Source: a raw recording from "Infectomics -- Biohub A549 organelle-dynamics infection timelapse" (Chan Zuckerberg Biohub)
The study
Live A549 human lung adenocarcinoma cells carrying fluorescent reporters are imaged in 3D over time on Mantis, a correlative label-free and light-sheet microscope. Three conditions were filmed with this marker, 81 fields each: uninfected (B2), dengue virus at MOI 5 (B3) and Zika virus at MOI 5 (B4). Fields of one well can overlap, so they are not independent replicates.

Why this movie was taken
It is one field of the dengue well in this systematic collection, not chosen for what it shows, and may be uneventful. Left: fluorescence, green = CAAX-mScarlet (plasma membrane), magenta = H2B-IFP (nucleus). Right: label-free phase of the same field, one plane. No channel reports which cells are infected. 11 frames, 120 min apart, 5 to 25 h after infection (taking the archive's 'hours post perturbation' as the first frame); 0.260 µm per pixel. Fluorescence is a projection that may not span the cells' whole depth, reduced in size, gamma 0.7, fixed contrast; the brightest parts can saturate. Bleaching, drift and focus were not corrected.

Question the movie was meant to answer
How, if at all, do cell shape, plasma membrane, nuclei and cell number change over this period in a dengue-exposed well, compared with the uninfected and Zika wells?

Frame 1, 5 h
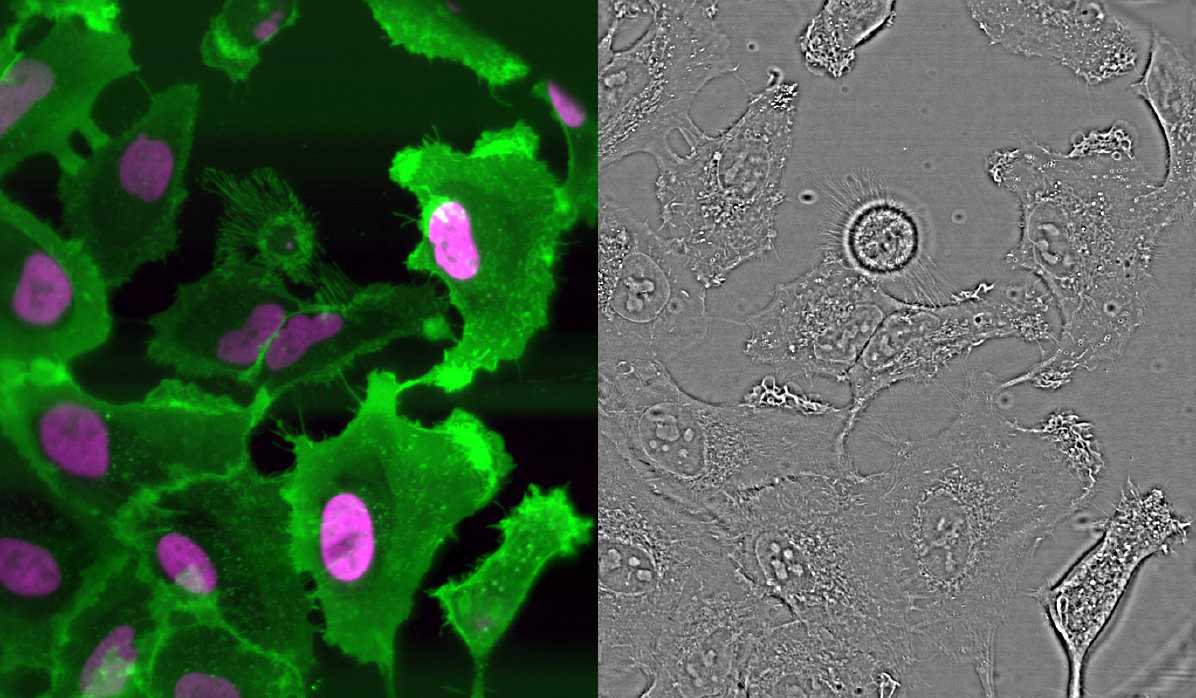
These A549 cells are epithelial-derived lung carcinoma cells that spread, crawl and divide on the substrate. The prenylated CAAX tail holds mScarlet at the inner face of the plasma membrane, so it reports cell edges, folds and protrusions, while H2B-IFP marks chromatin. Dengue, a positive-strand RNA virus, is known to enter by endocytosis and replicate on remodelled ER, with new virions typically released from roughly a day onward. The movie therefore asks whether shape, membrane, nuclei or cell number change across about one replication cycle, though nothing here shows which cells are infected.

At 5 h most cells look healthy: they are flat and spread, with smooth oval nuclei and clear nucleoli in phase. Several are probably motile, since CAAX concentrates at edges where phase shows folded ruffles, and thin processes link neighbours. Two cells lie with nuclei pressed against a shared membrane, possibly recent sisters. One cell has rounded up, leaving radiating retraction fibres on the substrate. It could be entering mitosis or detaching to die; its near-absent H2B signal does not decide, because the projection may miss the body of so tall a cell. Reporter levels vary between cells, most likely through uneven expression, so brightness alone says nothing about infection.

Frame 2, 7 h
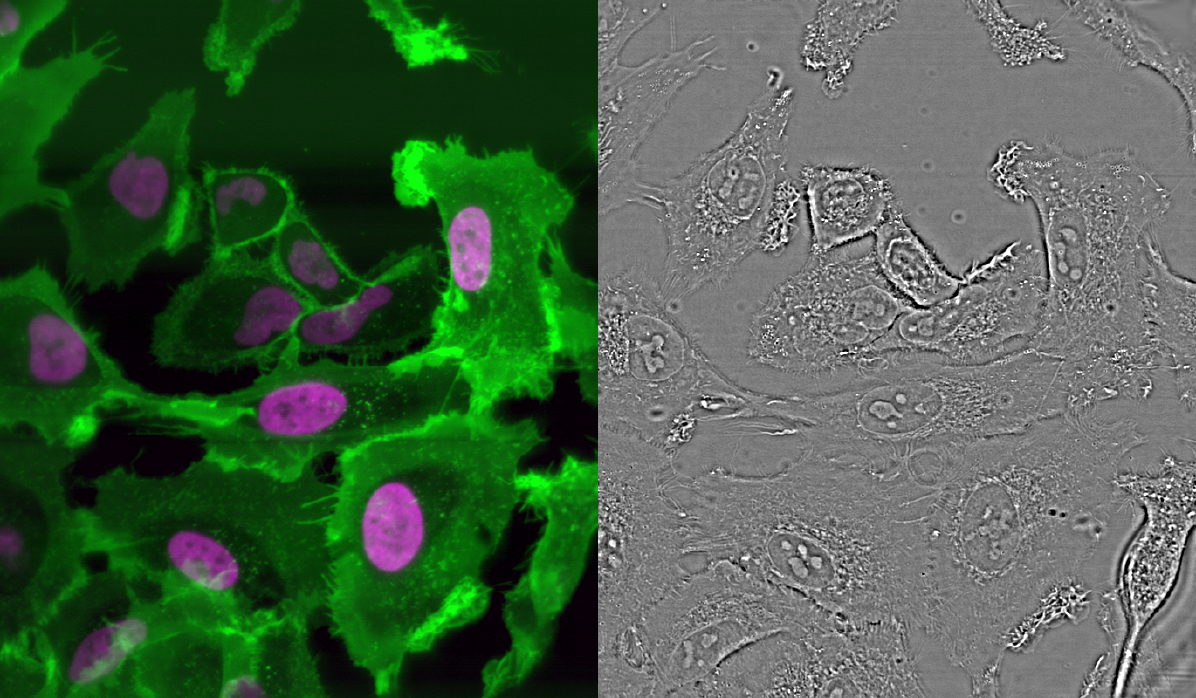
The rounded cell was in mitosis, which settles the earlier doubt: in its place two small, compact cells now sit side by side, each with its own H2B-labelled nucleus and a CAAX-lined boundary. Phase shows nuclear structure in both and the daughters starting to flatten, so division finished and nuclei reformed within two hours. They lie along the line of the two main fans of retraction fibres. In other adherent cells such fibres pull on the mitotic cortex and help orient the spindle, so the same probably happened here.

The neighbours are actively crawling. An elongated cell now fills the gap below the earlier nuclear pair, probably the one that ruffled toward it at 5 h, with its tail stretched behind. The large cell below has withdrawn its upper extension and rebuilt its ruffle elsewhere. The pair's nuclei stay bent and lobed, perhaps squeezed by neighbours. None of this points to dengue damage; at least one cell could still divide.

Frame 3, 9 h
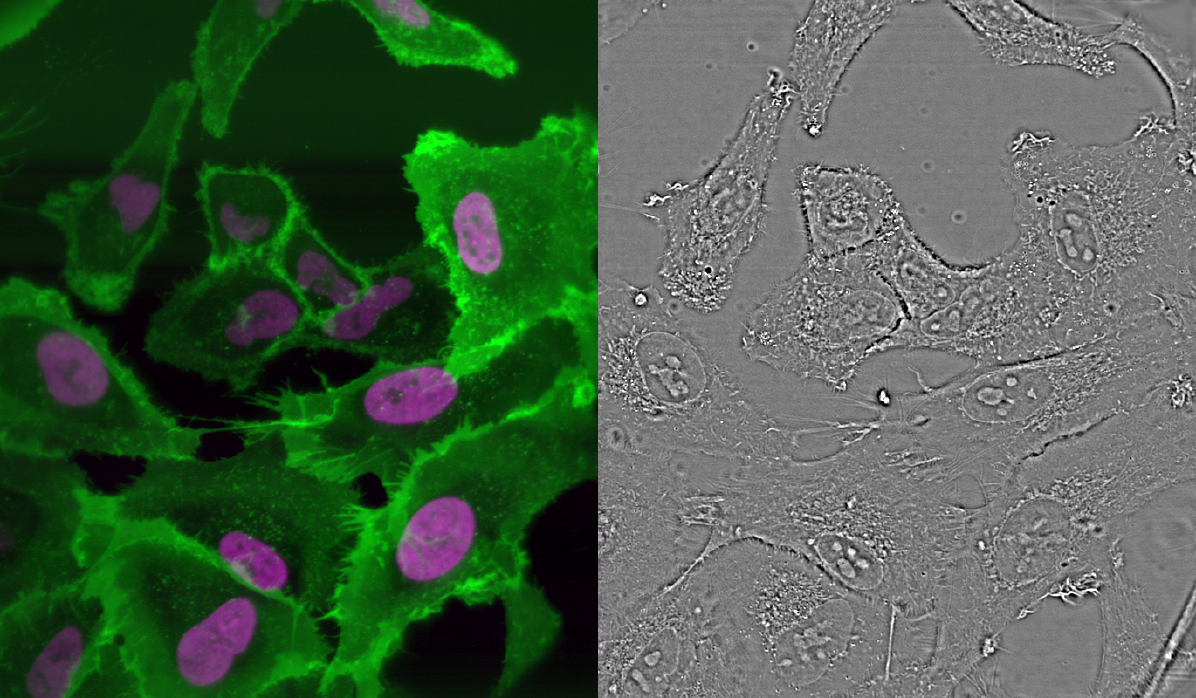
Crawling dominates this interval. The elongated cell has pulled its long tail off the substrate: its nucleus has advanced by more than its own length, away from the neighbour its tail had reached. Its rear is now a broad fringe trailing thin CAAX-labelled retraction fibres, probably membrane tethers still held at old adhesions while actomyosin contraction draws the cell body forward. The large cell below has extended along it and carried its nucleus the same way. The upper-left cell has lost the ruffle beside the daughters, narrowed and built ruffles elsewhere, so it has probably repolarised.

The daughters still touch but are respreading differently. The lower has flattened, lost most of its dark phase rim and begun to push between the nuclei of the pair beneath, reaching the right-hand one; the upper stays compact. Their nuclei are bent and lobed, as in that pair, and H2B is weak in all four. Squeezing by neighbours may therefore not be the whole cause; shared ancestry is possible.

No new mitosis or death is visible. Cells crossing the field edge make local counts unreliable, and nothing here points to dengue.

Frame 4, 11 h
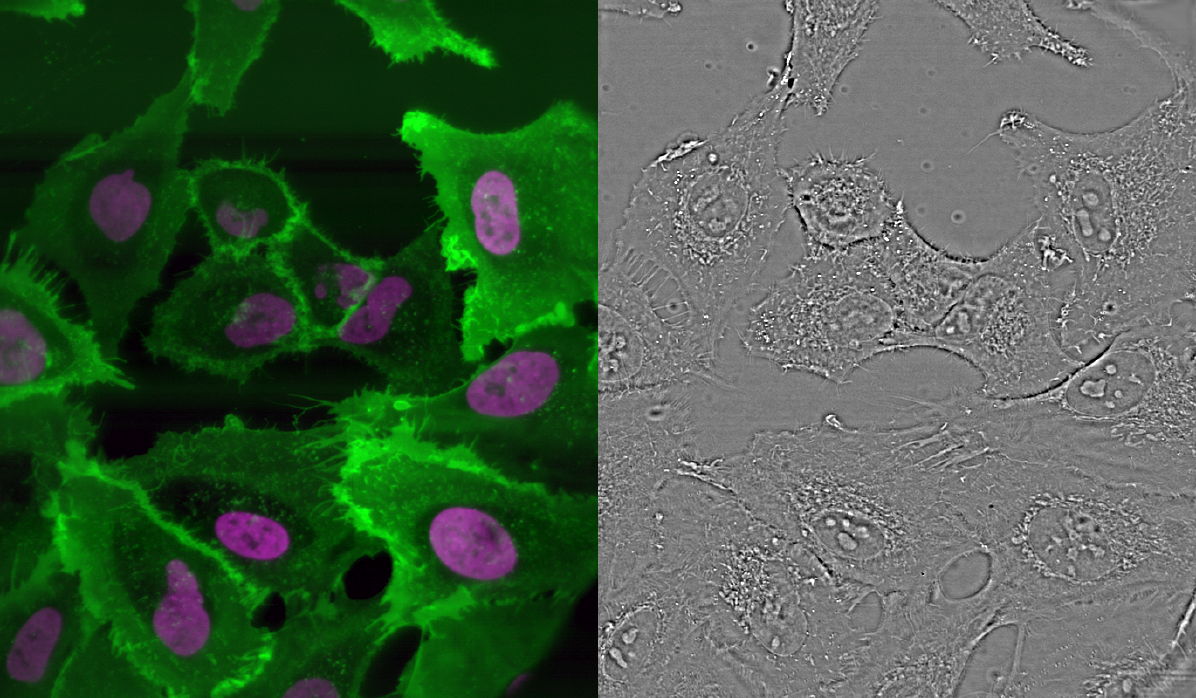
The lower daughter has finished wedging itself between the two older neighbours. Its nucleus now lies against that of the older right-hand cell, across a CAAX-lined border, while the older left-hand cell has been separated from its former partner. Losing that contact has let the left-hand cell's nucleus become fuller and smoother. The daughter's own nucleus is lobed and shows a small separate H2B body, either a micronucleus from the recent division or a lobe joined out of view. The upper daughter is still compact four hours after division was first seen.

Crawling continues around them, with no mitosis or death in view. The elongated cell has carried its nucleus about another nucleus-length in the same direction, its rear still a CAAX-rich fringe with thin fibres, so its migration has persisted for about four hours. The large cell below has changed axis: its upper extension is gone, its nucleus has turned, and it has spread over the bare gap beside it. The upper-left cell has broadened into a flat sheet, and its indented nucleus has become rounder, probably as spreading tension reshapes it. The left-hand cell has withdrawn, leaving fibres where its edge had been. A lower-left nucleus has become pear-shaped, perhaps from crowding or a cytoskeletal pull. None of this is specific to dengue.

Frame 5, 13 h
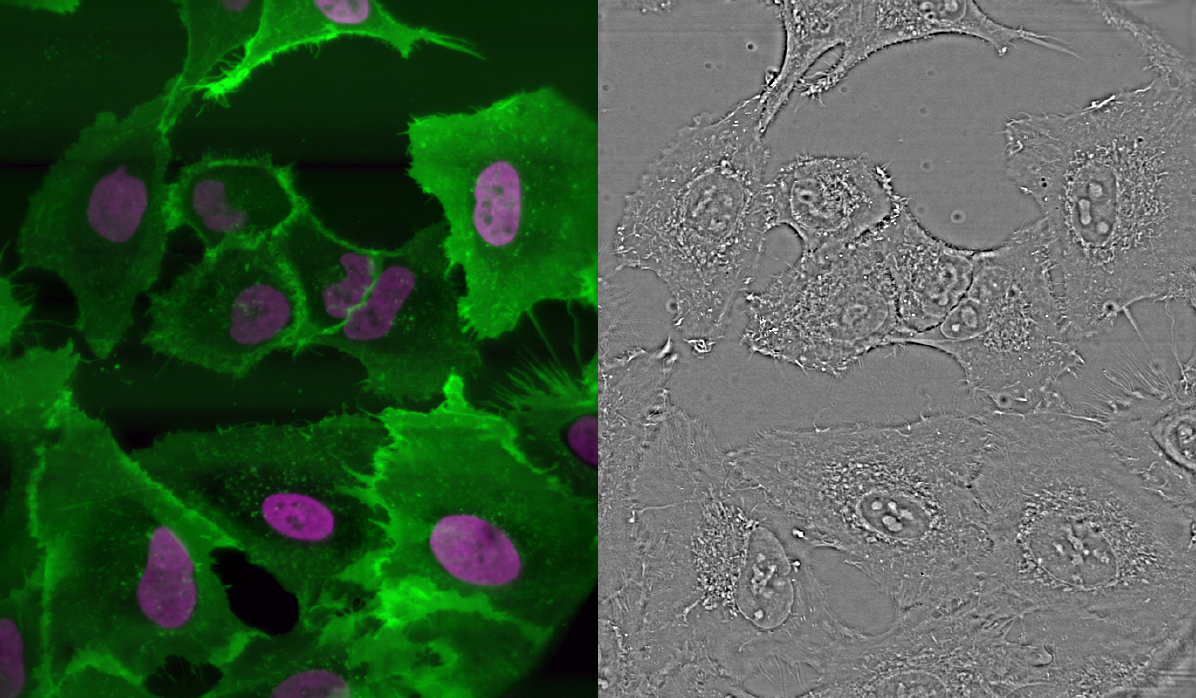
Cells keep exchanging territory by crawling, again without mitosis or death in view. The cell wedged above the large lower cell, probably the persistent migrant, has pulled its long rear out from between its neighbours and carried its nucleus about one length toward the field edge, leaving a fan of CAAX-labelled retraction fibres. The large cell has spread into the vacated space while its nucleus stayed put, so its edge is advancing without whole-cell translocation. Release from contact may have permitted this. Below, one small gap in the sheet has closed and the other has widened. A cell has crawled in at the top to touch the narrow cell there, while the left-hand cell has mostly left.

Nuclear distortion is partly reversible: the pear-shaped nucleus has lost its narrow neck, and the older left-hand neighbour's nucleus, lobed while it was pressed against its partner, is now a smooth oval. The lower daughter's separate H2B body is no longer distinct from its C-shaped nucleus, favouring a joined lobe over a micronucleus. The upper daughter remains compact, though its dark phase rim has shortened. Nothing here is dengue-specific.

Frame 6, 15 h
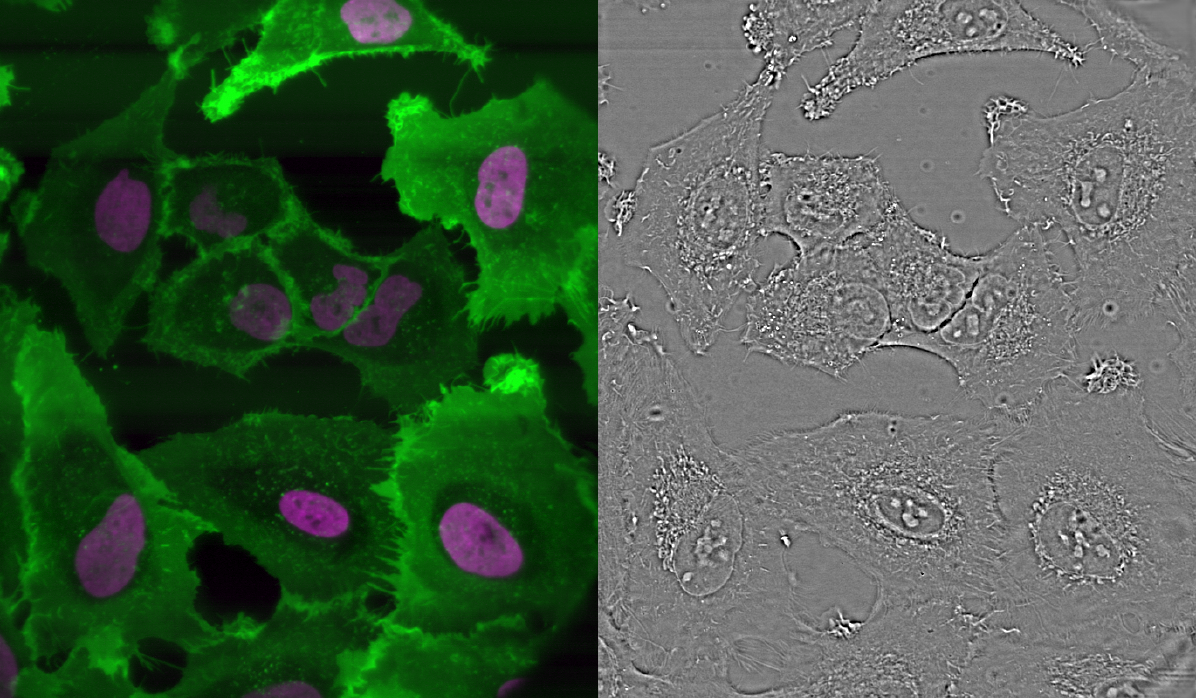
The crawling cells are now probing open space with compact, folded protrusions. The upper-right cell has spread over the gaps beside it and grown a CAAX-bright ruffle at its corner, and the large lower cell has built a bigger one where it had a small tab. Phase shows tangled folds in both while their nuclei stay smooth and intact, so these are probably actin-driven ruffles rather than apoptotic blebs. The top cell has pulled free of the narrow cell it touched, and ruffles at both ends suggest competing fronts. The persistent migrant has carried its nucleus out of view, and its fan of retraction fibres is gone.

The upper daughter has finally flattened: most of its dark phase rim is gone and its border is now a broad fringe, eight hours after division was first seen. The lower daughter and the older right-hand cell keep lobed nuclei, the daughter's with a clearer waist, and a dark phase seam marks their contact. The older left-hand nucleus stays a smooth oval. No mitosis or death is visible, and ruffling alone does not indicate dengue.

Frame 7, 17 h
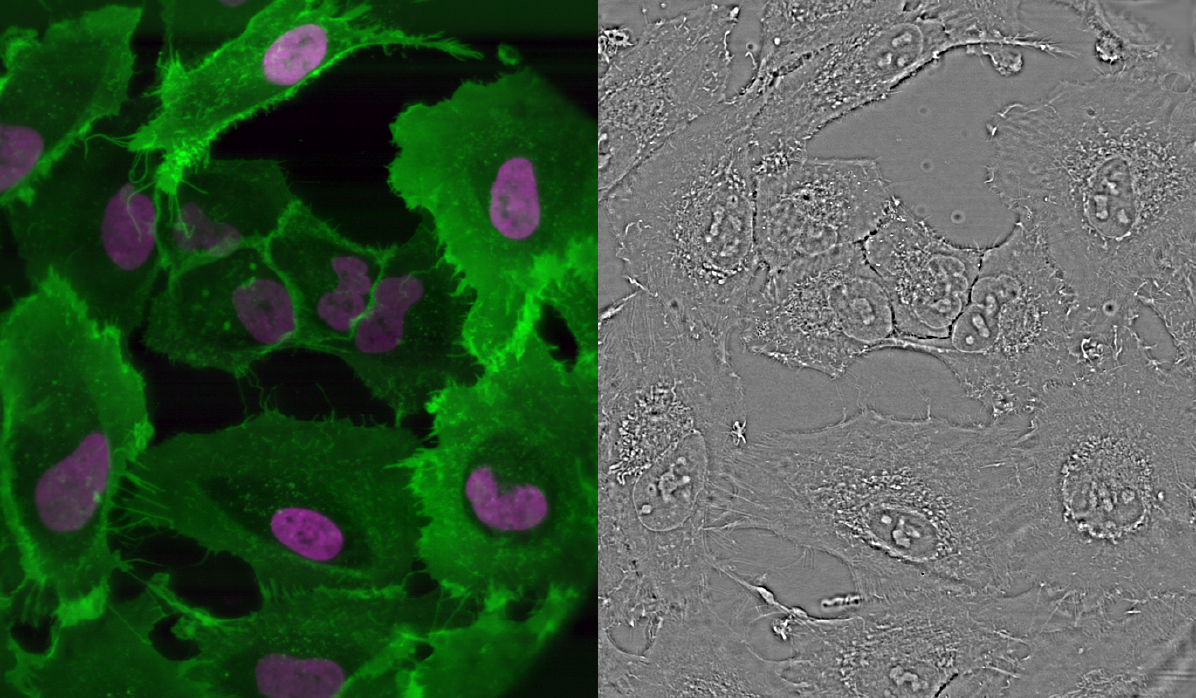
The large lower-right cell now shows the most notable change: its smooth oval nucleus has acquired a deep notch and become kidney-shaped within two hours. Nucleoli remain visible in phase and H2B is not condensed into mitotic chromosomes or pyknotic fragments, so the envelope is probably being indented by force or by a perinuclear structure. In other work, flavivirus-remodelled ER gathers into large compartments beside the nucleus (PMC10754076), which could in principle press on it, but a centrosome and Golgi cluster or a change in cell tension could do the same, and the daughters' bent nuclei warn against assigning it to dengue.

This cell and its upper neighbour have resorbed their ruffles and now meet along a jagged border. The top cell has resolved its competing fronts: its nucleus moved toward the daughters, its opposite end became a long tail, and its fibres now overlie the upper daughter, which has spread further. The left-hand cell, the one whose nucleus was pear-shaped at 11 h, has retracted, leaving fibres to its neighbour. The lower daughter's nucleus has a tighter waist. No mitosis or death is visible.

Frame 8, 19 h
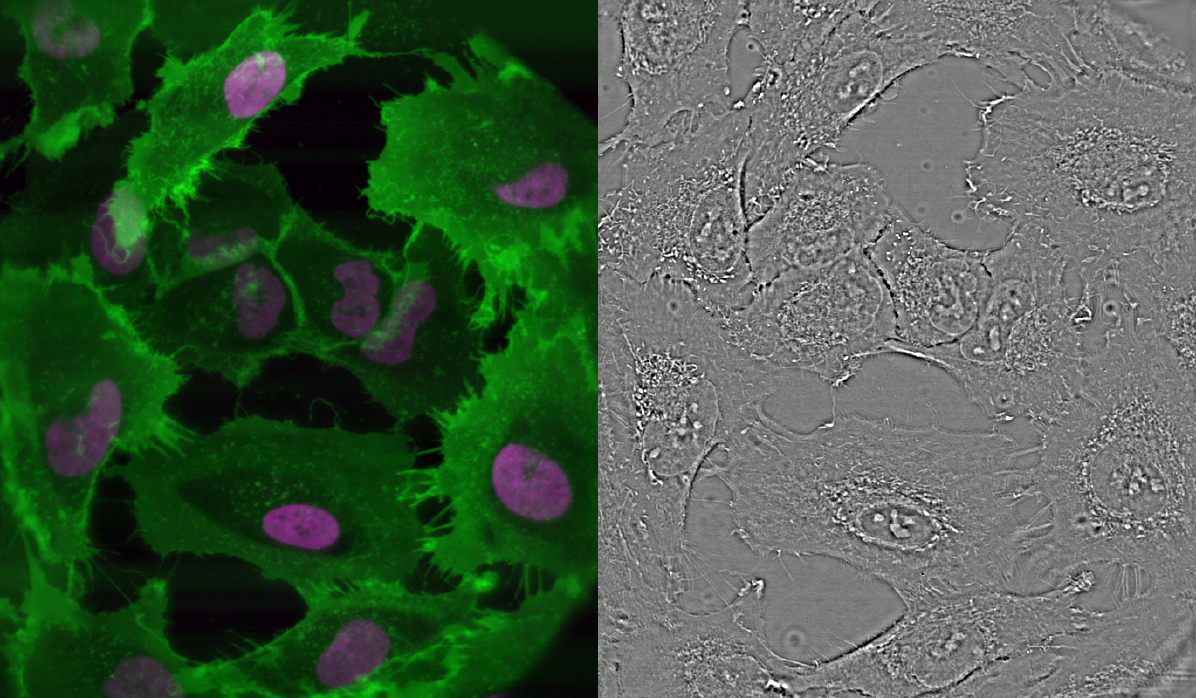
The kidney-shaped nucleus of the lower-right cell has recovered a smooth, full oval, so that deep notch was transient. This weakens a persistent perinuclear structure such as a growing viral replication compartment, and favours changing cell tension or a mobile centrosome and Golgi cluster. Other nuclei have deformed meanwhile: the left-hand cell's has acquired a deeper cleft as that cell respread rightward with a fringe of protrusions, and the upper-right cell's has become a short crescent as its front edge advanced into the gap. Nuclear shape is thus changing as cells move, though whether movement causes each change is unproven.

The top cell has carried its nucleus further along the same path, shortening its tail, and its front now overlies the upper-left cell's nucleus. Among the daughters and their older neighbours, cell edges now overlap: CAAX bands cross the older right-hand cell's nucleus, probably where the lower daughter's border rides over or under it, and the upper daughter's nucleus, where it meets the older left-hand cell. CAAX puncta cluster beside or over that left-hand cell's nucleus, probably endosomes or Golgi-derived membrane. No mitosis or death is visible.

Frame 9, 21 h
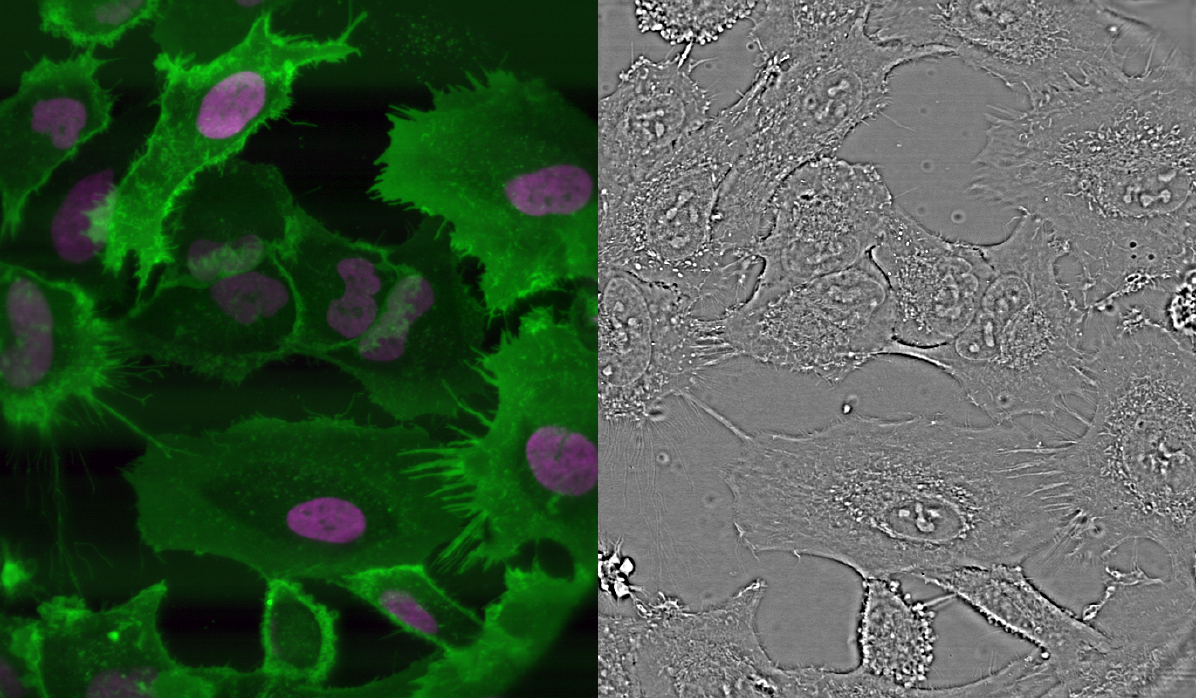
Division and death both appear in this interval. At the bottom, the single spread cell seen at 19 h has been replaced by two small, compact cells with CAAX-rich borders, still joined by a straight refractile thread, the likely cytokinetic bridge. One has a clear H2B nucleus here and an overlapping field shows a nucleus in the other, so these are daughters. At upper left a beaded, rounded cell at the edge is joined by a similar thread to a smaller cell below, where one larger nucleus lay before; this is probably another division.

The refractile clump at the right margin is a dying cell: the overlapping field shows its H2B broken into bright compact pieces beneath blebs, close to where a cell had an intact nucleus at 19 h. This fits apoptosis. The CAAX-bright clump at the left margin may be another, but drifting debris is possible. Neither can be tied to dengue from its timing alone.

The left-hand cell is contracting off the substrate: its nucleus has moved outward and lost most of its cleft, leaving long branched retraction fibres and a thick tether to the large central cell. Gaps around the central cell have opened and merged. The upper-right nucleus has gone from crescent to oval, again showing that these deformations reverse.

